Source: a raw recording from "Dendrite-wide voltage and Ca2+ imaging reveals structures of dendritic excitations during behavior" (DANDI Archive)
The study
The authors image voltage and calcium simultaneously across the dendrites of hippocampal neurons in behaving mice, to ask how electrical excitations and calcium signals are organised over the dendritic tree. Neurons carry AAV-delivered Voltron2 (loaded with JF608 dye; voltage) and GCaMP8m (brighter when calcium rises).

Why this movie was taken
It is one of many recordings, from several mice, collected to sample dendritic activity during behaviour; it was not chosen for what it shows and may be uneventful. Mouse C009 (male, C57BL/6J, 112 days), hippocampal area CA2, viewed from the side through an implanted prism with a spinning-disk one-photon microscope. The field holds dendrites of one or a few labelled neurons, with cell bodies where these lie in view. Only GCaMP8m is shown, not the 1 kHz voltage channel. Top: fluorescence, fixed contrast, gamma 0.7. Bottom: same field, dF/F against each pixel's 30th percentile in the clip, -2% (black) to +34% (white), slow fading divided out, lightly smoothed. Excerpt of raw frames 6393-8792 of 24271 (about 41.5 Hz), 12 averaged per movie frame: 200 frames, about 0.29 s apart, 0-57.52 s of clip time. Fast events are blurred. Rigid motion correction was applied; leftover motion can outline edges and specks. No scale, and no usable behaviour or reward times; the picture may be rotated or mirrored.

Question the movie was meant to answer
Does calcium change in the labelled cells during this period and, if so, where, when and over what extent?

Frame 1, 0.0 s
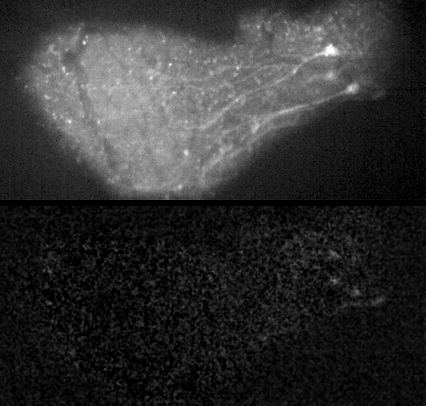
The labelled cells are probably CA2 pyramidal neurons. Two bright cell bodies and a dimmer one between them each lie where a process begins, and long, branching dendrites run from them side by side into a diffusely fluorescent neuropil, presumably their apical trees crossing toward the distal dendritic layers. The haze and puncta probably come from out-of-focus processes, and the dark stripe through the far neuropil is probably a blood vessel, which excludes the indicator.

In such neurons, synaptic input depolarises the dendrites, and spikes started near the soma can travel back into the tree. Both can open voltage-gated calcium channels, and NMDA receptors add calcium at active synapses. GCaMP8m brightens as it binds that calcium, so it reports spiking and strong dendritic excitation indirectly and with a lag. The question here is whether calcium rises stay in one soma or branch or invade whole trees, and whether cells act together.

At this moment the network is near rest. GCaMP8m is only slightly above baseline at the three somata and along a faint strip by the lowest cell, near a dim body at the tissue edge. That could be the tail of earlier spiking, although slight tissue motion could also contribute. The dendrites and distal neuropil show no clear calcium rise.

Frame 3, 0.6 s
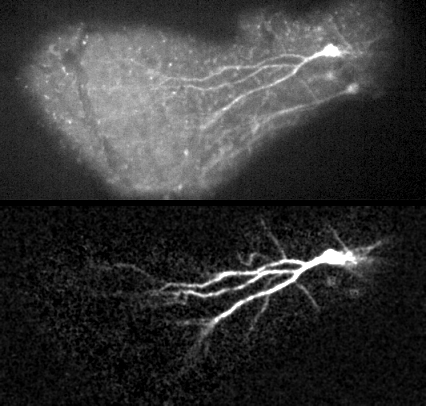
Two neighbouring neurons fire almost in succession, each raising calcium in its own soma and dendrites. The dim middle cell goes first: at 0.3 s GCaMP8m rises in its soma and along its apical dendrite, then falls most of the way to baseline by 0.6 s. Such a brief event fits a few spikes or a short burst. The upper soma and its nearest dendrite rise weakly in the same 0.29 s, so the upper cell probably already fires a little.

By 0.6 s the upper cell has a far larger response. Calcium fills its soma, apical trunk and three main branches beyond the display limit, and also reaches thin side branches and the processes behind the soma, probably basal dendrites. This is probably a burst or complex spike, with back-propagating spikes opening calcium channels throughout the tree. No local starting point is resolved at this frame rate. The signal fades toward the distal tips, where spikes may weaken, although out-of-focus haze also dilutes dF/F there.

The lowest cell stays near rest, so the event is cell-specific rather than shared by the whole network.

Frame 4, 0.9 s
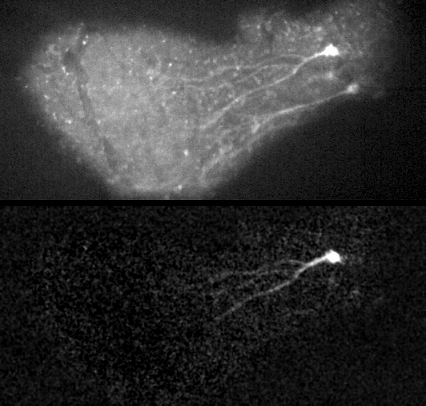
The upper neuron is now clearing the calcium from its burst, and it clears its thin processes first. Within about 0.3 s, GCaMP8m falls to near baseline in the fine side branches and the presumed basal dendrites, and to a faint trace in the two thinner main branches. The thicker main branch and apical trunk keep more signal, while the soma remains beyond the display limit, so its own decline cannot be measured here.

This gradient fits geometry: membrane pumps and exchangers remove calcium faster where there is more surface per volume, so thin dendrites recover before the trunk and soma. A few later spikes that reached the soma and trunk but weakened in the branches could also contribute; the voltage channel would be needed to tell. The fast, tree-wide fall argues against a long-lasting dendritic plateau continuing into this interval.

The other two cells show no clear new response, so the burst did not visibly recruit them.

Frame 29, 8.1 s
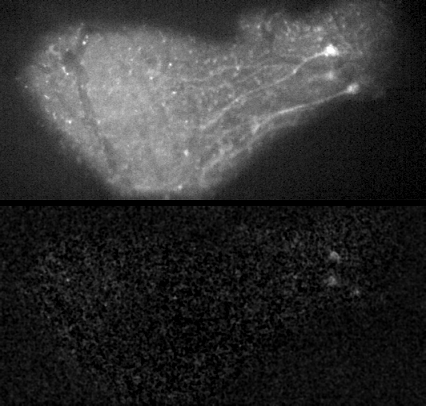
The neurons fire repeatedly, sometimes together and sometimes in turn, each raising calcium in its own tree. At 1.2 s the middle and lowest cells fill their somata and apical dendrites together, while a forked process entering from the tissue margin beyond the upper cell lights up too, probably a dendrite of a fifth neuron whose soma is out of view. The middle cell remains strong at 1.4 s, and by 1.7 s the upper cell bursts again through its whole tree. Its soma therefore stays bright after 0.6 s because it fires anew, not because calcium is cleared slowly.

At 3.8 s the upper cell repeats the whole-tree pattern. By 4.0 s the fourth neuron follows: calcium fills the dim body at the tissue edge, a thick dendrite passing beside the lowest soma, and a thin curved process, probably a basal dendrite or axon. The lowest soma and dendrite respond moderately at 4.3-4.6 s, and the fourth cell fires again, more strongly, at 5.8 s.

After a small middle-cell rise at 6.4 s, the upper neuron fills its tree once more at 6.9 s and holds much of that calcium at 7.2 s, so this burst probably lasts longer. Only faint somatic signals remain by 8.1 s.

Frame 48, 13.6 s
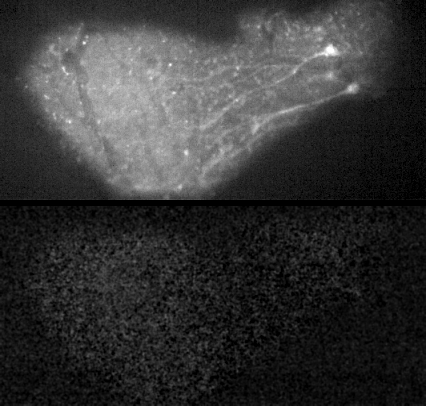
The neurons fire two or three more times and then fall silent as a diffuse signal builds in the distal neuropil. The fourth cell's apical dendrite rises weakly at 8.4 s. By 8.7 s the upper cell fills its soma and main branches, probably with a short burst, and the middle soma and its proximal dendrite respond with it; the fourth cell joins weakly and is still faintly active at 9.0 s. At 9.8 s a broad, blurred, forked streak appears for a single 0.29 s step. It lies off the middle cell's dendrite, and neither the upper nor the middle soma brightens with it, so it is probably a dendrite of another, out-of-focus neuron.

The middle soma and the fourth cell rise weakly once more at 11.6 s. The faint somatic crescents, which may be leftover calcium or slight motion, then disappear.

From about 11.9 s fluorescence climbs across the distal neuropil, reaching about 4% above its earlier level by 13.6 s and tracing no individual branch. The tissue starts to jitter slightly at the same moment, so the animal has probably begun to move. Summed asynchronous calcium in many out-of-focus dendrites or axons could produce the rise; blood-volume or focus changes remain possible.

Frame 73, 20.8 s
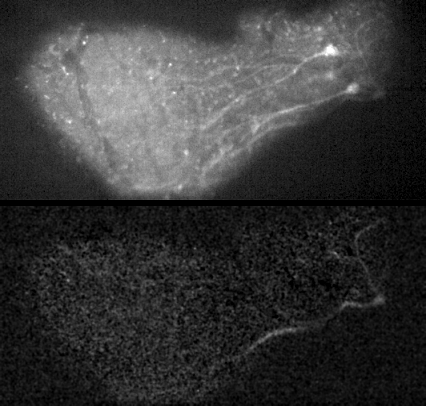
The resolved neurons stay quiet for more than six seconds, then the fourth neuron, at the tissue edge, fires again. It is faintly active from 20.2 s, and by 20.8 s GCaMP8m has risen clearly in its soma, its thick apical dendrite and the thin curved process on the opposite side, probably a basal dendrite, though an axon is possible. This is the same set of compartments as at 5.8 s. Calcium on both sides of the soma fits spikes spreading outward from near it, but the starting point is not resolved. The apical signal dims beside the lowest soma and brightens farther out, probably because overlapping fluorescence dilutes dF/F rather than because conduction fails. The lowest cell's own dendrite stays dark alongside, so the response is confined to one cell.

The diffuse neuropil signal peaks near 15 s at about 5% and is still about 4% up at 20.8 s. It is strongest in the distal layer and only about 2% around the somata. It spans the silence of the resolved cells and the period of increased tissue jitter, which eases around 20 s. A behavioural state such as movement could raise asynchronous input there while quieting these cells, but a blood-volume or focus change could contribute.

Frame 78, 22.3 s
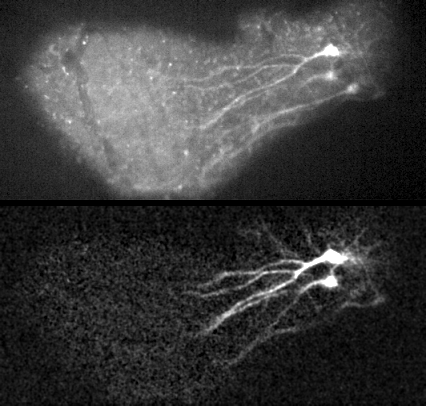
Several of the neurons now fire within the same short window, and this time all four resolved cells take part. The fourth neuron's response is almost gone by 21.1 s. At 21.7 s calcium rises strongly in the middle cell and modestly in the upper and lowest cells, somata and dendrites together, then starts to fall. The fourth neuron joins weakly at 22.0 s. By 22.3 s the upper and middle somata exceed the display limit and calcium fills the upper tree, including its presumed basal dendrites, while the fourth stays weak and the lowest soma is near baseline.

The weaker rises probably reflect a few spikes per cell, and the later surge bursts in two of them. Shared excitatory input or brief disinhibition could align them; recurrent CA2-CA3 collaterals are known to launch the population bursts of sharp-wave ripples [PMC12589087], but chance overlap remains possible and order within each 0.29 s is lost. The lowest cell's dropout suggests excitability or input still differs between cells. The thin process between the upper and middle somata could simply be an overlapping dendrite, so it does not show a connection.

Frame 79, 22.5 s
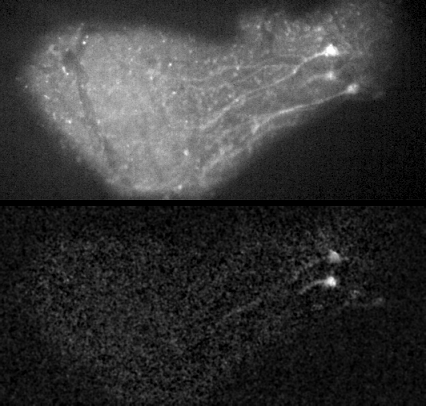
The surge subsides, and the two strongly active neurons recover at different rates. The upper cell clears most of its calcium within one 0.29 s step: its soma drops from beyond the display limit to a modest signal, while its fine side branches and presumed basal dendrites return to near baseline. This fast fall suggests a short burst with little firing afterwards, and it agrees with the view that the upper soma stayed bright after 0.6 s because the cell fired again.

The middle cell keeps more calcium in its soma and proximal apical dendrite. A faint streak below the upper cell's thicker branch follows the course of the middle cell's own farther dendrite, so some calcium probably remains there too. The middle cell may have fired slightly later or longer, or it may buffer or extrude calcium more slowly. Its hidden peak could also have been higher. The fourth cell fades weakly, and the lowest stays near rest, so no further resolved neuron is recruited in this step.

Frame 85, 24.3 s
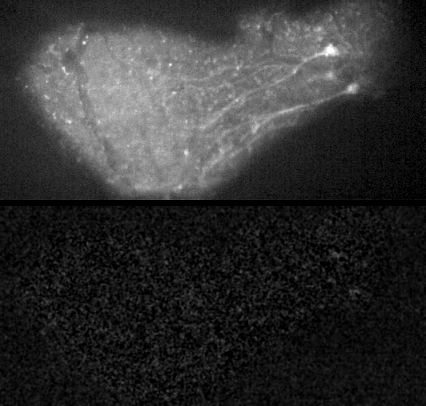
The upper and middle neurons keep firing, now out of step, before the group falls quiet. At 22.8 s the middle cell refills its soma and a forked apical tree far into the neuropil while the upper soma stays dim. By 23.1 s the upper cell has burst again, invading its apical branches, while calcium in the middle cell is falling. This alternation suggests shared excitation with cell-specific spike timing, though inhibition or chance could produce it. The fourth cell responds only weakly.

The thin process running from the middle soma past the upper one brightens with the middle cell alone, so it is probably a basal dendrite of that cell.

Both trees clear by 23.4 s, leaving somatic traces that fade further by 24.3 s. Such rapid recovery fits short bursts rather than a sustained plateau. Meanwhile the diffuse distal neuropil signal falls from about 4% at 22.3 s to about 1% by 24.3 s, so it wanes as the cells resume firing rather than growing with it. It is therefore unlikely to be the blurred glow of the resolved trees.

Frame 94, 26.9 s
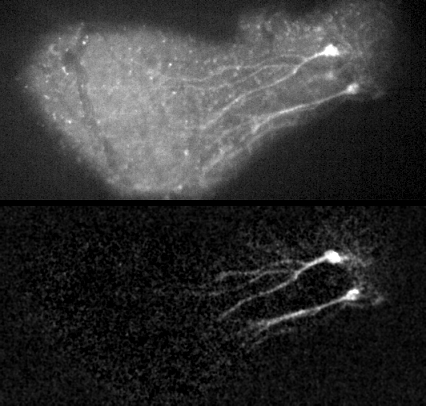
Neuronal activity resumes with changing partners, and the lowest cell now joins with its strongest response so far. At 25.1 s calcium rises modestly in the upper neuron's soma and dendrites, and weakly in the fourth cell's soma and apical dendrite. By 25.4 s the upper cell alone has surged, filling its branches and presumed basal dendrites, probably with a burst. It keeps much of that calcium at 25.7 s, when the fourth cell responds again.

At 26.0 s the upper dendrites have cleared, and the lowest soma and apical dendrite respond alone among the trees. By 26.3 s the lowest cell has recovered while the upper cell fires again in its soma, trunk and branches, with the middle soma and, faintly, its apical dendrite. At 26.9 s the upper and lowest somata exceed the display limit together, both apical trees fill, and the fourth cell joins weakly; the middle cell is now nearly quiet.

The lowest cell's dropout at 22.3 s was therefore not a fixed inability to respond strongly. Partners that change within a second fit shared excitation filtered by each cell's momentary input, inhibition and excitability, though chance overlap remains possible.

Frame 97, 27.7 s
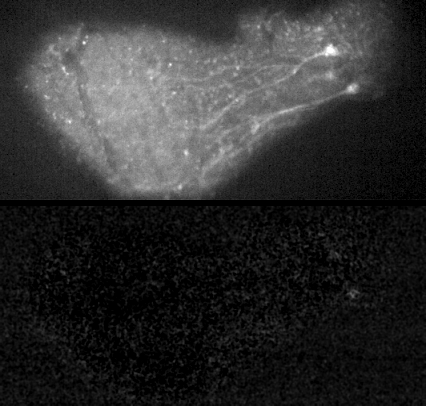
The joint activity ends with the lowest cell outlasting its partner, after which all the resolved neurons return to near rest. By 27.2 s the upper cell has cleared its whole dendritic tree and keeps only a faint somatic signal, whereas the lowest soma is still beyond the display limit and calcium still fills its apical dendrite out to the fork. The fourth cell is only faintly visible.

By 27.5 s the lowest cell's dendrite has also dropped to baseline, within a single 0.29 s step, leaving a modest signal in the soma. Because its dendrite empties about as fast as the upper cell's once the fall begins, slow calcium extrusion probably does not explain the delay. More likely it fired later or for longer, so the two bursts overlapped without matching spike for spike.

By 27.7 s only a faint trace remains, mainly at the lowest soma, again consistent with slower recovery where there is less membrane per volume. No other resolved tree is recruited.

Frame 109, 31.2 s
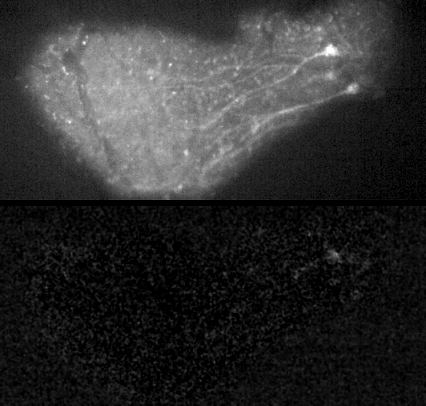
The neurons fire in succession rather than as one group. The fourth cell leads: by 28.3 s calcium fills its tissue-edge soma, its long apical dendrite and the thin process behind the soma, with a fainter, curved side branch also visible. This is its most extensive response so far, probably a burst that back-propagates well. Its apical signal continues past the lowest soma into the neuropil, supporting dilution over conduction failure there. Most of the calcium has cleared by 28.6 s, but the fourth cell brightens again weakly at 28.9 and 29.5 s, so a few more spikes are likelier than slow clearance.

The lowest cell then rises at 29.8 s and bursts by 30.1 s, filling its soma and apical dendrite, and the upper cell follows by 30.6 s with a moderate response in its main branches. The middle soma responds at 28.3 s, again at 28.9 s with the fourth cell, and then accompanies both later events, with much weaker dendritic calcium, perhaps because it fires fewer spikes.

By 31.2 s only the upper soma and a dendritic trace remain. Shared excitation with staggered recruitment could produce this sequence, but it does not show that one cell drives the next.

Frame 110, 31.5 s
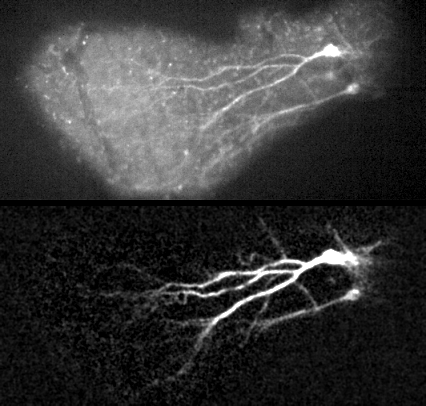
The upper neuron fires again, probably a strong burst, and the lowest neuron joins it with a smaller response. Within one 0.29 s step, calcium in the upper cell goes from a somatic and dendritic trace to beyond the display limit in the soma, trunk and long stretches of all three main branches. GCaMP8m also rises in thin oblique side branches and in the presumed basal dendrites behind the soma. This spread on both sides of the soma fits spikes back-propagating through the whole tree, though dendritic excitation could help drive the burst, and the starting point is unresolved.

The lowest soma and its apical dendrite brighten moderately, probably from fewer spikes. The middle cell shows only a faint somatic signal, and the fourth cell is not clearly recruited, so the joint activity remains selective. One of the upper cell's side branches meets the lowest cell's dendrite in projection, but that crossing does not show a contact or signal transfer between them.

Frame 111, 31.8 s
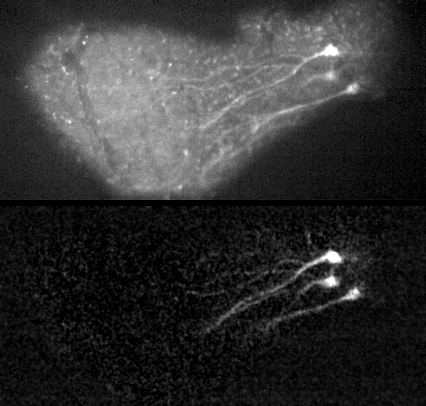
The upper neuron is clearing calcium from its burst while the middle neuron becomes active, so the joint activity shifts between cells rather than stopping. Within 0.29 s the upper cell's presumed basal dendrites and fine side branches fall to near baseline and its two thinner main branches to faint traces. Its trunk and thicker branch keep a moderate signal and the soma stays beyond the display limit, matching the earlier surface-to-volume gradient, although a few later spikes could help maintain it.

Calcium now rises strongly in the middle soma and its proximal apical dendrite, probably from a few spikes or a short burst. Short stretches of the thin process toward and beyond the upper soma also brighten, supporting its assignment to the middle cell. A second streak beside the upper cell's thicker branch may be the middle cell's farther dendrite.

The lowest cell holds much of its moderate signal in soma and dendrite. Because its dendrite emptied within one step at 27.5 s, further spikes probably sustain it. The fourth cell is not clearly recruited.

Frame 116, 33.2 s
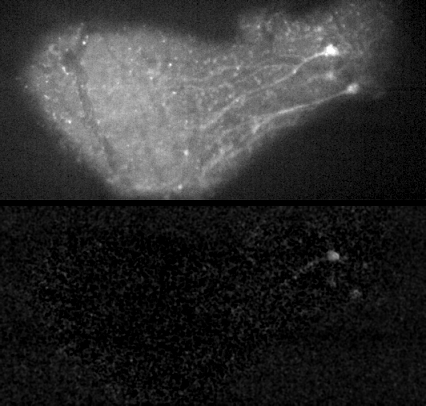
The network pauses briefly, then the upper neuron bursts again with partly different partners. By 32.1 s the upper, middle and lowest cells have cleared nearly all their dendritic calcium together, so whatever firing sustained them at 31.8 s had probably stopped. Only faint somatic traces remain through 32.7 s.

At 33.0 s calcium again fills the upper cell's soma, main branches and presumed basal dendrites. The middle soma rises moderately with little dendritic signal, and the fourth cell joins weakly after a faint hint at 32.7 s. The lowest cell stays near rest. The forked process at the tissue margin, seen at 1.2 s, lights up at the same time, separate from the resolved trees. It is probably a dendrite of a fifth neuron whose soma is out of view. Its two clear responses in the clip so far both coincide with firing in the middle cell and at least one other neuron, which makes shared input more plausible without proving it.

By 33.2 s only the upper soma, with a trace in its trunk, and faint somatic signals in the middle and lowest cells remain, which fits short bursts.

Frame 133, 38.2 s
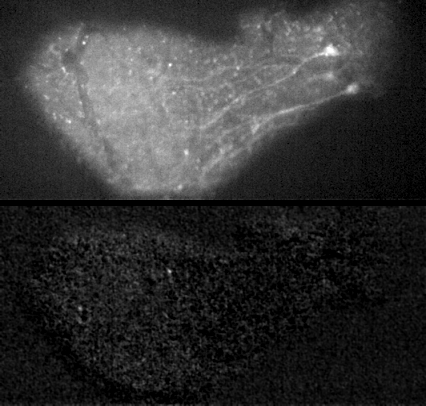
A brief sequence of firing ends the active period. The fourth cell rises faintly along its dendrite at 34.1-34.4 s and again, a little more strongly, at 35.3 s, probably from a few spikes each time. By 35.6 s the upper cell fires with it, and at 35.8 s the lowest cell joins the upper with a strong response in soma and apical dendrite, probably a back-propagating burst. Processes behind the two somata also brighten, probably basal dendrites, though which cell owns the arc between them is unclear. The upper cell's calcium then peaks at 36.1 s, while the lowest cell is already falling and the middle soma rises only weakly.

By 36.4 s the lowest cell is nearly clear, while the upper keeps calcium in its soma and trunk. At 27.2 s the lowest cell had outlasted the upper one, and here the upper fires later, so this reversal favours variable firing over a fixed difference in extrusion. Both are near rest by 37.3 s.

From about 37 s the neuropil signal climbs again, to about 3% by 38.2 s, and tissue jitter returns at 37.3-37.6 s. The dark tissue rim and darkened upper soma confirm a small shift. Movement of the animal probably accompanies this switch.

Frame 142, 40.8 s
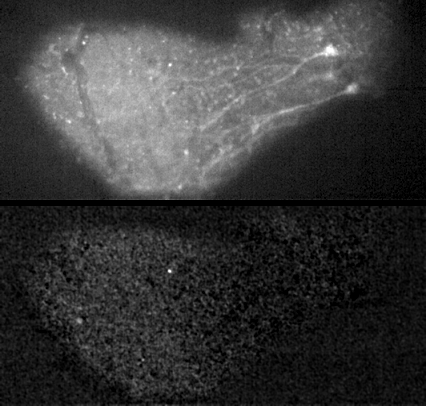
The resolved neurons stay near rest for the whole interval: no soma or tree shows a clear GCaMP8m rise. The group therefore pauses after the 36 s bursts, with no sign of a plateau or burst large enough to fill a dendrite. Isolated spikes could still pass undetected.

The distal neuropil, by contrast, keeps brightening, from about 3% at 38.2 s to about 6% at 40.8 s, strongest in the distal layer and about 2% around the somata. It is elevated near 39.0-39.3 s, when the dark tissue rim and bright specks are nearly absent, and fine image detail is not lost, so a simple shift or defocus probably does not explain all of it. Asynchronous calcium in many out-of-focus dendrites or labelled axons could produce such a slow, unstructured rise without firing the resolved cells, but a blood-volume change or focus drift remains possible.

This repeats the combination seen after 12 s: neuropil up, resolved cells silent, tissue jittering more. A behavioural state, probably movement, could drive all three.

The brightest neuropil specks fade and return together with the rim, and the lowest soma darkens at 40.8 s, so these changes probably reflect motion rather than local synaptic calcium.

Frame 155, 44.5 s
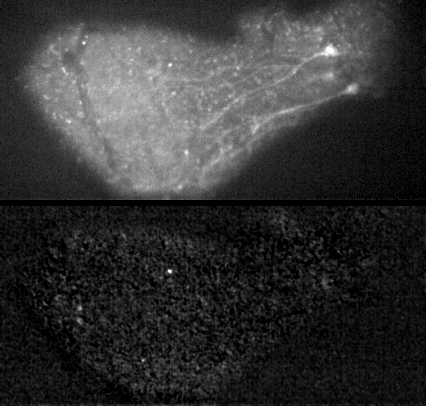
The resolved neurons remain quiet, extending their pause to about eight seconds after the 36 s bursts, while the diffuse signal in the distal neuropil begins to subside. The neuropil is still about 5% above its quiet level at 41.9 s, then dims gradually to about 3%, roughly half its peak, by 44.5 s. The resolved dendrites cleared their calcium within a few tenths of a second after bursts, so one synchronous volley would probably not leave so slow a tail. Dwindling asynchronous activity in many out-of-focus processes could, but so could slow focus drift or a blood-volume change; the tissue rim is dark again at 44.5 s.

The middle soma is faintly brighter at 42.8 s and again at 44.5 s, with no clear dendritic rise. A few spikes are possible, but the brightening is partly beside the soma and close to the background flicker, as motion would leave. The persistent sharp neuropil speck, seen even when the rim darkening is weak, does not spread along a branch, so it gives no good evidence of dendritic excitation.

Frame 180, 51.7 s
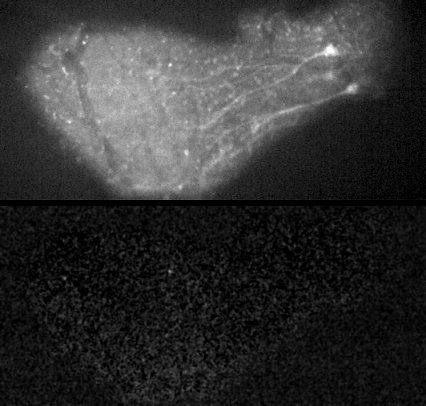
The resolved neurons show no new clear calcium rise, so the quiet period that followed the 35.8 s bursts probably continues to 51.7 s, about sixteen seconds in all. The upper, middle, lowest and fourth cells' somata and dendrites stay near baseline, and the faint middle-soma signal of 44.5 s leaves no sustained or tree-wide response. Because these cells can clear a burst in well under a second, the absence of leftover calcium rules out prolonged firing better than it rules out brief or isolated spikes. Lower excitatory drive or stronger inhibition could keep the group silent, but GCaMP8m cannot separate these.

The distal neuropil keeps a weak, patchy signal of a few percent through about 49.4 s and is dimmer over much of its extent by 51.7 s, with no branch or wave of activity. The brightest specks weaken together as the dark tissue rim fades by 46.8 s, supporting motion or focus over synaptic calcium there.

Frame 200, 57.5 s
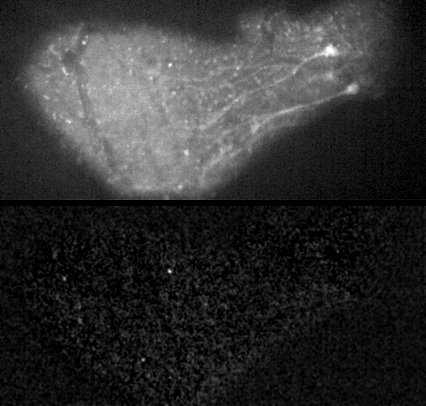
The middle neuron ends the long silence. At 56.4 s calcium fills its soma up to the display limit, its proximal apical dendrite and both apical branches, one of them far into the neuropil. Thin processes on the opposite side of the soma, running past the upper cell, also brighten, probably its basal dendrites. This is the same tree that responded at 0.3 and 1.4 s, so it probably fires a short burst that back-propagates well; the starting point is not resolved. By 56.7 s only a weak trace remains near the soma, showing how quickly this cell clears calcium. The upper, lowest and fourth cells do not join, so about 20 s after the 36 s bursts activity returns in one neuron alone.

Before this, the brightening near the lowest soma at 53.8-54.6 s lies beside rather than in the soma, as motion would leave, and the upper soma is dark with a bright point beside it. Bright neuropil puncta strengthen together without spreading along branches, which also fits a small shift. The distal neuropil rises slightly again near 55 s.

A cell that fires fully while the tissue still jitters shows that the silence is not a loss of focus on its dendrites. Lower excitation or stronger inhibition could cause it.

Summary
The labelled cells are probably CA2 pyramidal neurons, each sending an apical tree across the neuropil. Spikes and dendritic excitation open calcium channels, and GCaMP8m reports that calcium with a lag. The cells were active in two periods, 0-11.6 s and 20-36.4 s. In both they fired singly, in quick succession, or together with changing partners: for example middle, lowest and a fifth neuron's dendrite at 1.2 s, upper and middle at 8.7 s, all four within 21.7-22.3 s, and upper and lowest at 26.9 and 35.8 s. The upper cell burst most often (0.6, 1.7, 3.8, 6.9, 8.7 s and at least seven times after 22 s). Strong events filled soma, apical branches and presumed basal dendrites, probably through back-propagating bursts. Dendrites usually cleared within a few tenths of a second, while somata often kept a residue, as expected where there is less membrane per volume. Between and after these periods the resolved cells were silent for about 8 s and then about 20 s, until the middle cell fired alone through its whole tree at 56.4 s. During both silences the distal neuropil brightened by about 5-6% and the tissue jittered about twice as much, probably because the animal moved; the movie carries no behaviour record to confirm this.

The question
Yes, calcium changed repeatedly in all four resolved neurons between 0.3 and 36.1 s, in the middle cell again at 56.4 s, and in a probable fifth neuron's dendrite at 1.2 and 33.0 s. Strong rises often spanned soma and much of the tree (upper cell at 0.6, 1.7, 3.8, 6.9 and 31.5 s; fourth at 5.8 and 28.3 s; upper and lowest at 26.9 and 35.8 s; middle at 1.4 and 56.4 s), whereas weaker ones stayed mainly in the soma and proximal dendrite. No convincing single-branch event appeared; a blurred streak at 9.8 s probably belongs to an out-of-focus neuron. The movie answers clearly which cells responded and roughly when, but only partly how far: haze dilutes distal dF/F, strong signals exceed the display limit, and each frame averages 0.29 s. Starting points, spike counts, and the origin of the slow neuropil signal remain unresolved.

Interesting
1. Neuropil and cells alternate. The distal neuropil rose at about 12-23 s and 37-45 s, two to three times more in the distal layer than around the somata, while the resolved cells were almost entirely silent and tissue jitter doubled. Another recording from the same mouse shows the same three changes together. A behavioural state such as locomotion could quiet these cells while raising asynchronous distal activity. I am confident of the coincidence, much less of the cause: blood volume or focus could contribute, although fine image contrast was kept. Test: record running speed and a calcium-insensitive marker, with sparser labelling or optical sectioning.

2. Active partners change. The upper cell burst with the middle at 22.3 and 26.3 s, but with the lowest at 26.9 and 35.8 s. Common input filtered by momentary excitability could do this. I am confident of the changing pairs, but not of the cause. Test: compare spike timing in the voltage channel with shuffled data, ideally with field-potential recordings to detect ripples.

3. The order of recovery reverses. The lowest cell outlasts the upper at 27.2 s, but clears first at 36.4 s, when the upper had fired later. This favours variable burst timing and length over fixed extrusion rates, with moderate confidence. Test: fit calcium decay after the last spike in the voltage trace.

